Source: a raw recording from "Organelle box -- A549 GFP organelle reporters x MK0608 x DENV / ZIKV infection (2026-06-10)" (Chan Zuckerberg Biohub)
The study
Live A549 human lung adenocarcinoma cells, each well carrying one GFP organelle marker and one mCherry virus reporter, are filmed with or without dengue or Zika virus, and with MK-0608 (an inhibitor of viral genome replication) or its solvent DMSO.

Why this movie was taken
It is one of 16 fields of the Zika virus plus DMSO (vehicle) well, to compare with the MK-0608 and uninfected wells. Top left: GFP-G3BP1, a stress granule marker (maximum projection, which may not span the whole cell depth). Top right: label-free phase, one plane. Bottom left: mCherry pAL17, a Zika translocation sensor; from general knowledge, such sensors are anchored in the endoplasmic reticulum and move to the nucleus if cut by the viral protease. Bottom right: merge, GFP green, mCherry magenta. Spinning-disk confocal, 0.352 µm per pixel. Only 4 frames, at 0, 6, 12 and 18 h after the first; filming began a few hours after virus was added, dose not given. Cells can move, divide or detach unseen between frames. Contrast is fixed, gamma 0.7; bright parts can saturate. Bleaching, drift and focus are uncorrected.

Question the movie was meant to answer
Do the distributions of G3BP1 and of the sensor change over 18 h in virus-exposed cells without the drug, and if so, when and in which cells?

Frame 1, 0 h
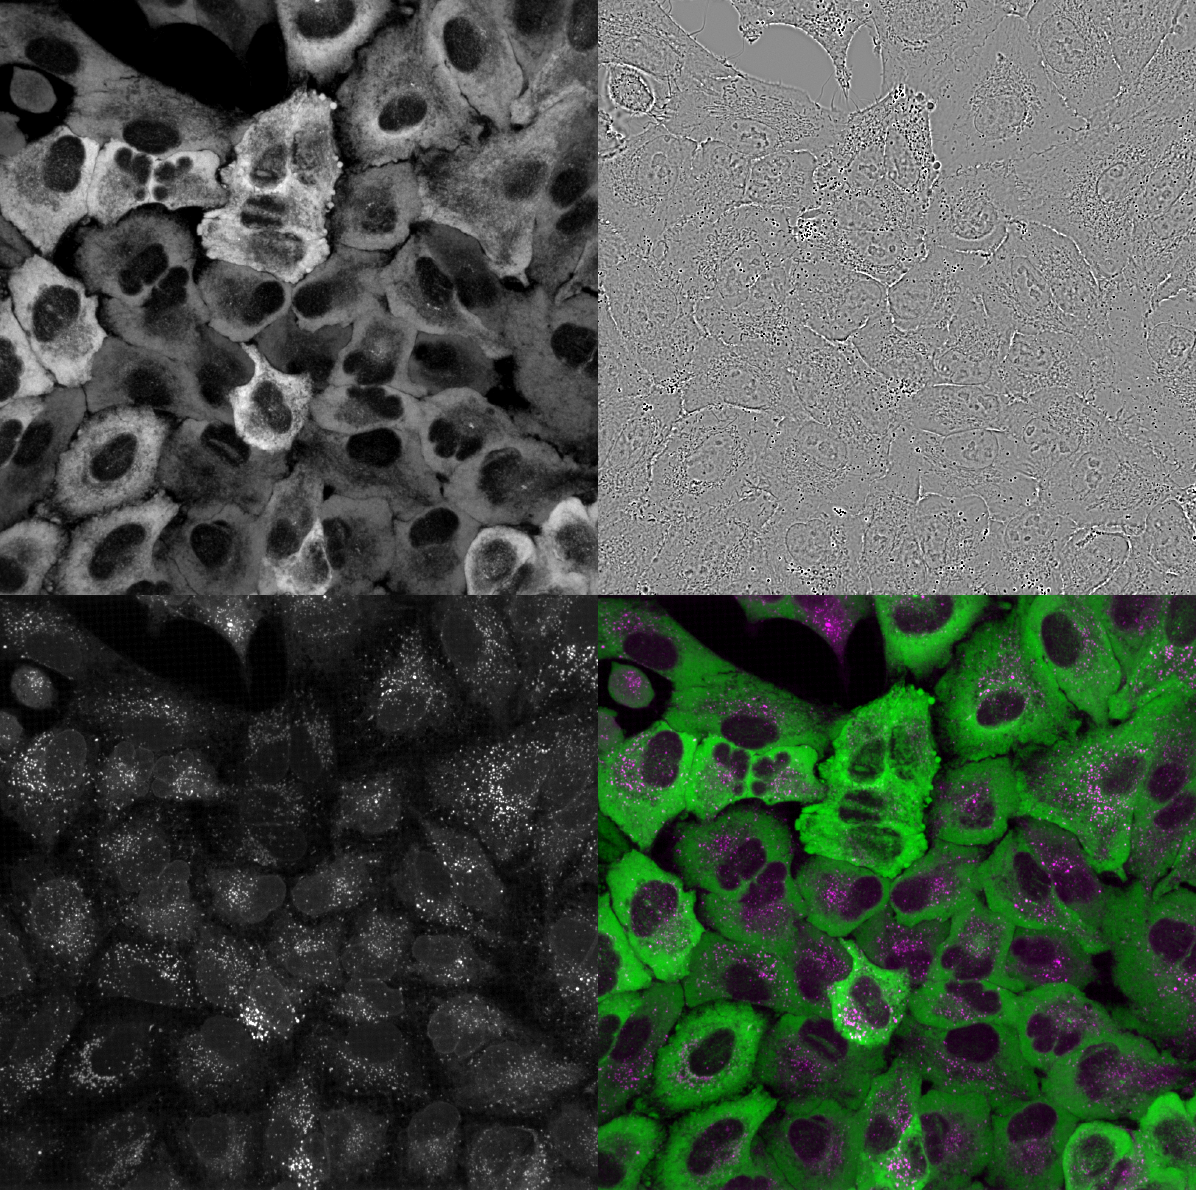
These A549 cells form a nearly confluent epithelial sheet, and each carries two reporters that Zika could redistribute in different ways. G3BP1 is an RNA-binding protein that normally stays dispersed in the cytoplasm. When translation initiation stalls, it condenses with untranslated mRNAs into stress granules. Work elsewhere shows that Zika often limits this response, so infection need not produce granules. The sensor should stay tethered to the ER until the viral NS2B-NS3 protease cuts it and frees mCherry to enter the nucleus. With only DMSO present, genome replication is not blocked, so viral protease can build up in any cell that becomes infected.

At this first time point neither switch has clearly been thrown. G3BP1 fills the cytoplasm smoothly and leaves the nuclei dark, with only a few tiny bright specks in isolated cells, too sparse to call stress granules. Its level varies widely between neighbours, most likely from unequal reporter expression. The sensor lies in perinuclear puncta over a faint cytoplasmic haze, and no nucleus stands out as filled. The puncta are probably sensor clusters or mCherry held in lysosomes, not evidence of cleavage. Several cells have lobed or multiple nuclei this early, so that shape alone cannot mark infection. Uninfected cells and cells early in infection would look alike here.

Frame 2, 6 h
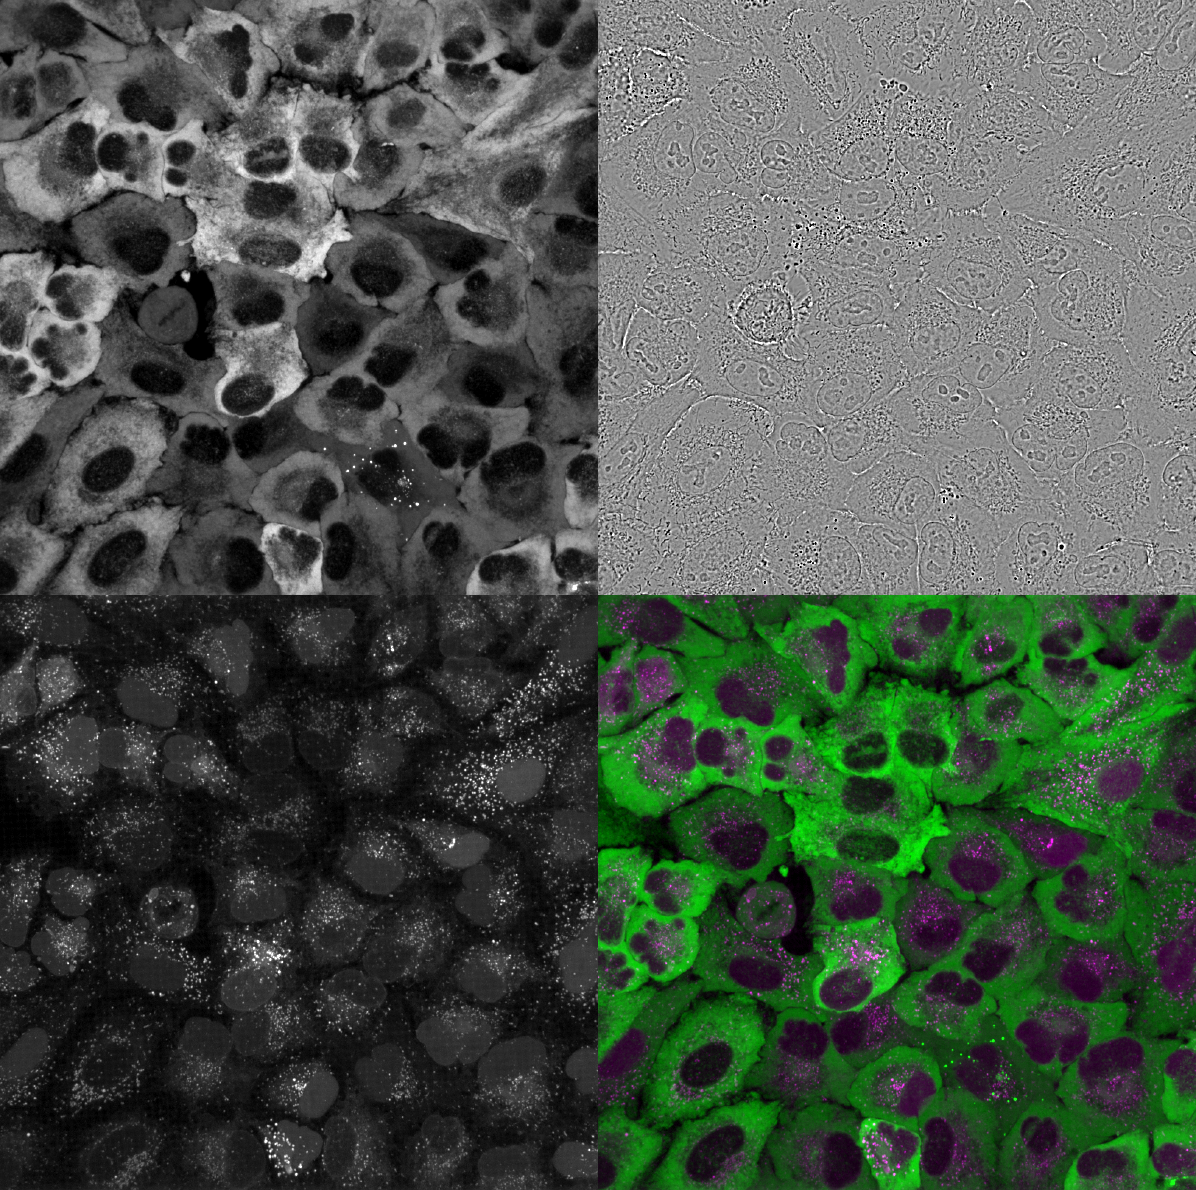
Viral protease has probably become active in much of the sheet. About half the measurable nuclei now hold at least 1.5 times the sensor signal around them, against about one in six at 0 h. Two cells toward the right side stand out most, as expected if NS2B-NS3 has cut mCherry from its ER tether. In an uninfected DMSO field at this time only about one nucleus in eight is that high, and in two infected MK-0608 fields about one in four or fewer, so virus-independent release is unlikely to explain the change. The response is uneven. The large oval-nucleus cell at lower left keeps its puncta but a dark nucleus, so it is probably uninfected or at an earlier stage. The bright G3BP1 cluster also has dark nuclei, but its sensor signal is weak and tells less.

G3BP1 mostly stays smooth, even where nuclei have filled, fitting Zika's known restraint of stress granules or simply an early stage. One low-expressing cell is the exception: its G3BP1 has condensed into bright cytoplasmic foci. Its nucleus is dim but still about twice as bright as its own cytoplasm, so its sensor has probably been cut too. The foci may be stress granules, or the smaller RNase L-dependent bodies that A549 cells form when they sense double-stranded RNA (PMC7008361).

The sheet remains viable, having closed its upper gap, and one rounded cell shows a chromosome-plate-like dark bar, probably metaphase.

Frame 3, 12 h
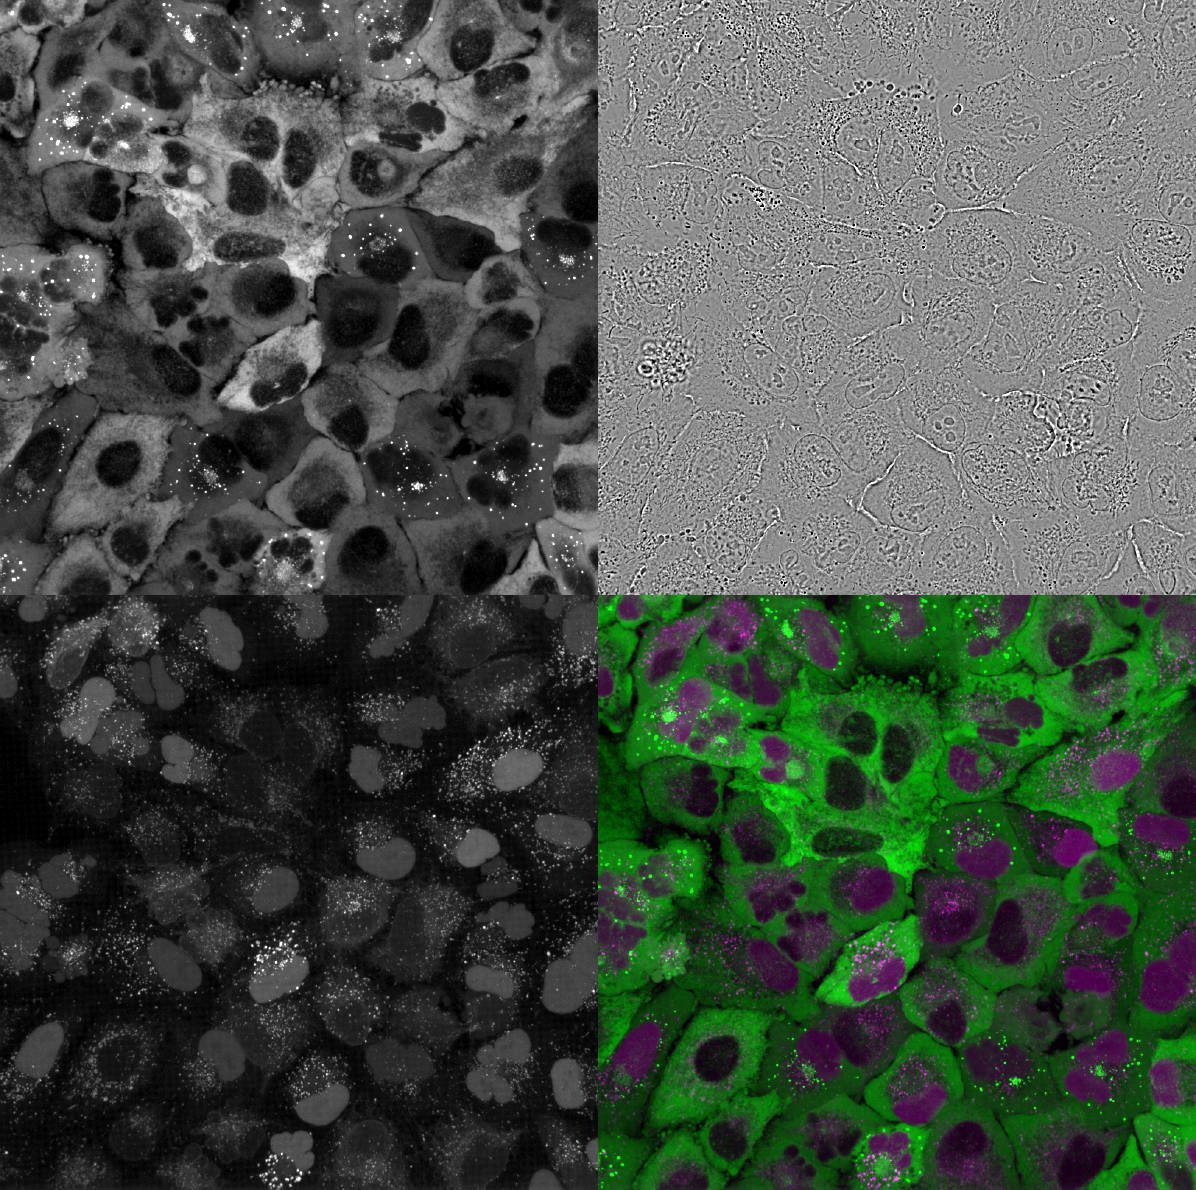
G3BP1 condensation has spread from one cell to at least 16: bright foci about 1 µm across lie scattered toward the cell edges, with a tighter cluster beside the nucleus. An uninfected DMSO field shows none of this, and two infected MK-0608 fields remain essentially smooth at this time, so the foci probably depend on viral replication. Sensing of viral double-stranded RNA is a likely trigger. PKR would stall translation and build stress granules, whereas RNase L, which Zika activates (PMC8177694), would make smaller, rounder G3BP1 bodies, the usual form in A549 cells (PMC7008361, PMC10830107). This marker cannot tell them apart. The perinuclear clusters could instead be G3BP1 near viral replication membranes, seen in Huh7 cells (PMC6613768) but not in an A549 study using cells without RNase L (PMC10830107).

Nuclear sensor signal has strengthened, and the cytoplasm around filled nuclei has darkened, as expected if tethered sensor is being used up. Several cells that at 6 h had filled nuclei and smooth G3BP1, including those at the left edge, now hold foci, so sensor release came first in them. Filling is not sufficient, since the two strong cells from 6 h are still smooth. The bright G3BP1 cluster and the large oval-nucleus cell remain smooth and dark-nucleated.

A blebbing cell at the left edge, itself carrying foci and small sensor-filled nuclear fragments, is probably dying. Toward the lower right, two adjoining cells with cell-wide sensor haze and no clear large nuclei have probably just divided.

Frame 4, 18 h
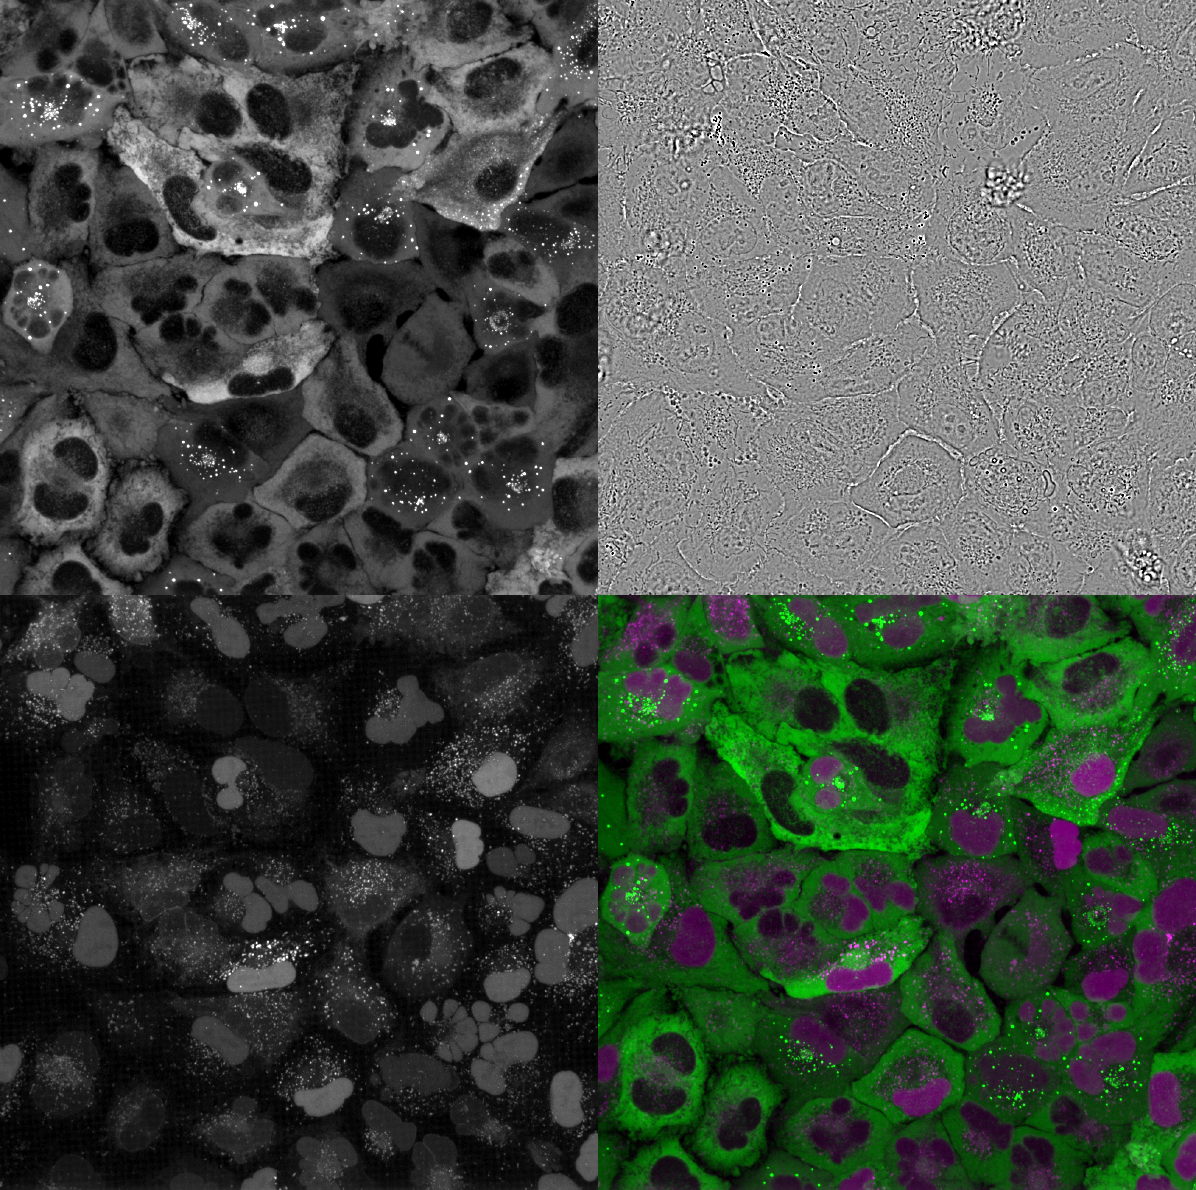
G3BP1 condensation is now turning over between cells more than spreading: roughly the same number of cells hold foci as at 12 h, because new cells join while others are lost. The cell on the right with one of the strongest nuclear sensor signals at 6 h had smooth G3BP1 at 12 h and now has fine foci along its margin. The small cell with filled nuclei beside the bright G3BP1 cluster has probably done the same. Sensor release thus again precedes condensation, though the other early strong cell stays smooth, so the delay varies or some cells restrain it.

Condensation is lasting or recurrent: the first cell to form foci, at 6 h, still holds them. The bright cluster remains smooth and dark-nucleated, so infection seems patchy even now. A two-nucleus cell, also smooth and dark-nucleated, stands where the large oval-nucleus cell was, suggesting its nucleus has divided. Another cell with smooth G3BP1 shows a metaphase-like plate. Its sensor cannot be read while the nuclear envelope is open.

Death is probably increasing. One granule-bearing cell near the lower right corner has collapsed into a blebbed body packed with G3BP1. The left-edge granule group has thinned to one compact cell with a many-lobed nucleus. The granule-rich cell near the bottom edge is no longer in its place and may have detached or moved out of view. Where two cells were probably dividing at 12 h, two neighbours now hold many small, sensor-filled nuclear bodies, only one of them with foci, so faulty mitosis may have made these. Lobed nuclei also occur without virus.

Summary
In this sheet the sensor should report viral protease cleaving an ER-tethered mCherry, and G3BP1 condensation should report stress or antiviral RNA sensing. At 0 h G3BP1 was smooth and the sensor lay in perinuclear puncta, with no filled nucleus standing out. By 6 h about half the measurable nuclei held diffuse sensor, probably from NS2B-NS3 activity, while one cell had G3BP1 foci. By 12 h nuclear sensor had strengthened, cytoplasm around filled nuclei had darkened, and at least 16 cells held foci, both peripheral and beside the nucleus. At 18 h the number of such cells was about the same, as new ones formed foci and others were lost. A plausible chain is replication, protease accumulation, RNA sensing through PKR or RNase L, then G3BP1 condensation, but only the sensor and G3BP1 were seen. The foci could be stress granules or RNase L-dependent bodies, which A549 cells form in response to double-stranded RNA (PMC7008361). Responses were uneven: the bright G3BP1 cluster stayed smooth and dark-nucleated, other cells filled their nuclei without foci, and metaphase-like plates at 6 and 18 h showed that division continued. Blebbed bodies, some carrying foci, suggest death from 12 h.

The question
Largely answered. Both distributions change. Nuclei with at least 1.5 times the surrounding sensor rose from 17% at 0 h to 50, 64 and 69% at 6, 12 and 18 h. G3BP1 foci appear in one cell at 6 h, then widely at 12 and 18 h, mostly in cells with filled nuclei. An uninfected DMSO field stayed at 8 to 16% with no such foci, and an uninfected MK-0608 field was similarly flat. Another field of the infected DMSO well repeated the pattern. In two infected MK-0608 fields nuclear filling lagged and widespread foci were absent until 18 h, when filling reached 60 to 69%. Both changes therefore follow infection, and the drug appears to delay rather than prevent them, although each condition here is a single well. Several cells had filled nuclei with smooth G3BP1 at 6 h and foci at 12 h, and two more followed by 18 h, so sensor release usually precedes foci. The first granule-bearing cell was already both dim-filled and granular at 6 h, so its order is unknown. Six-hour gaps limit timing and cell tracking, and without viral staining infection of individual cells is inferred.

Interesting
1. At 12 h, two cells with filled nuclei hold a rounded G3BP1 patch against or over the nucleus, and similar patches occur in another field of this well. One, beside the bright cluster, probably forms foci by 18 h; near the other's place a blebbed body lies at 18 h. The patch could be a viral replication compartment, since Zika replication vesicles gather on one side of the nucleus in A549 cells (PMC13288479), but reports disagree on whether G3BP1 joins them (PMC6613768, PMC10830107). Confidence is low; test with double-stranded RNA and NS3 staining, and z-stacks.

2. The bright G3BP1 cluster never condenses, yet left-edge cells that were also bright at 6 h do so by 12 h. Reporter level alone therefore neither causes nor prevents foci; what sets the cluster apart is its dark nuclei. It may be a less susceptible clone or may simply have escaped infection. Confidence is moderate for the pattern, low for the cause; test by sorting on GFP before infection and measuring viral RNA. Staining for TIA1, which enters stress granules more than RNase L-dependent bodies, would help identify the foci.

3. At 18 h two neighbouring cells contain many small, sensor-filled nuclear bodies, and only one has foci. They stand where two cells had probably just divided at 12 h, so faulty mitosis is a good candidate, with nuclear fragmentation an alternative. Lobed nuclei are also common in uninfected wells, so a viral role is uncertain; test with frequent imaging of histone and membrane markers, with uninfected controls.

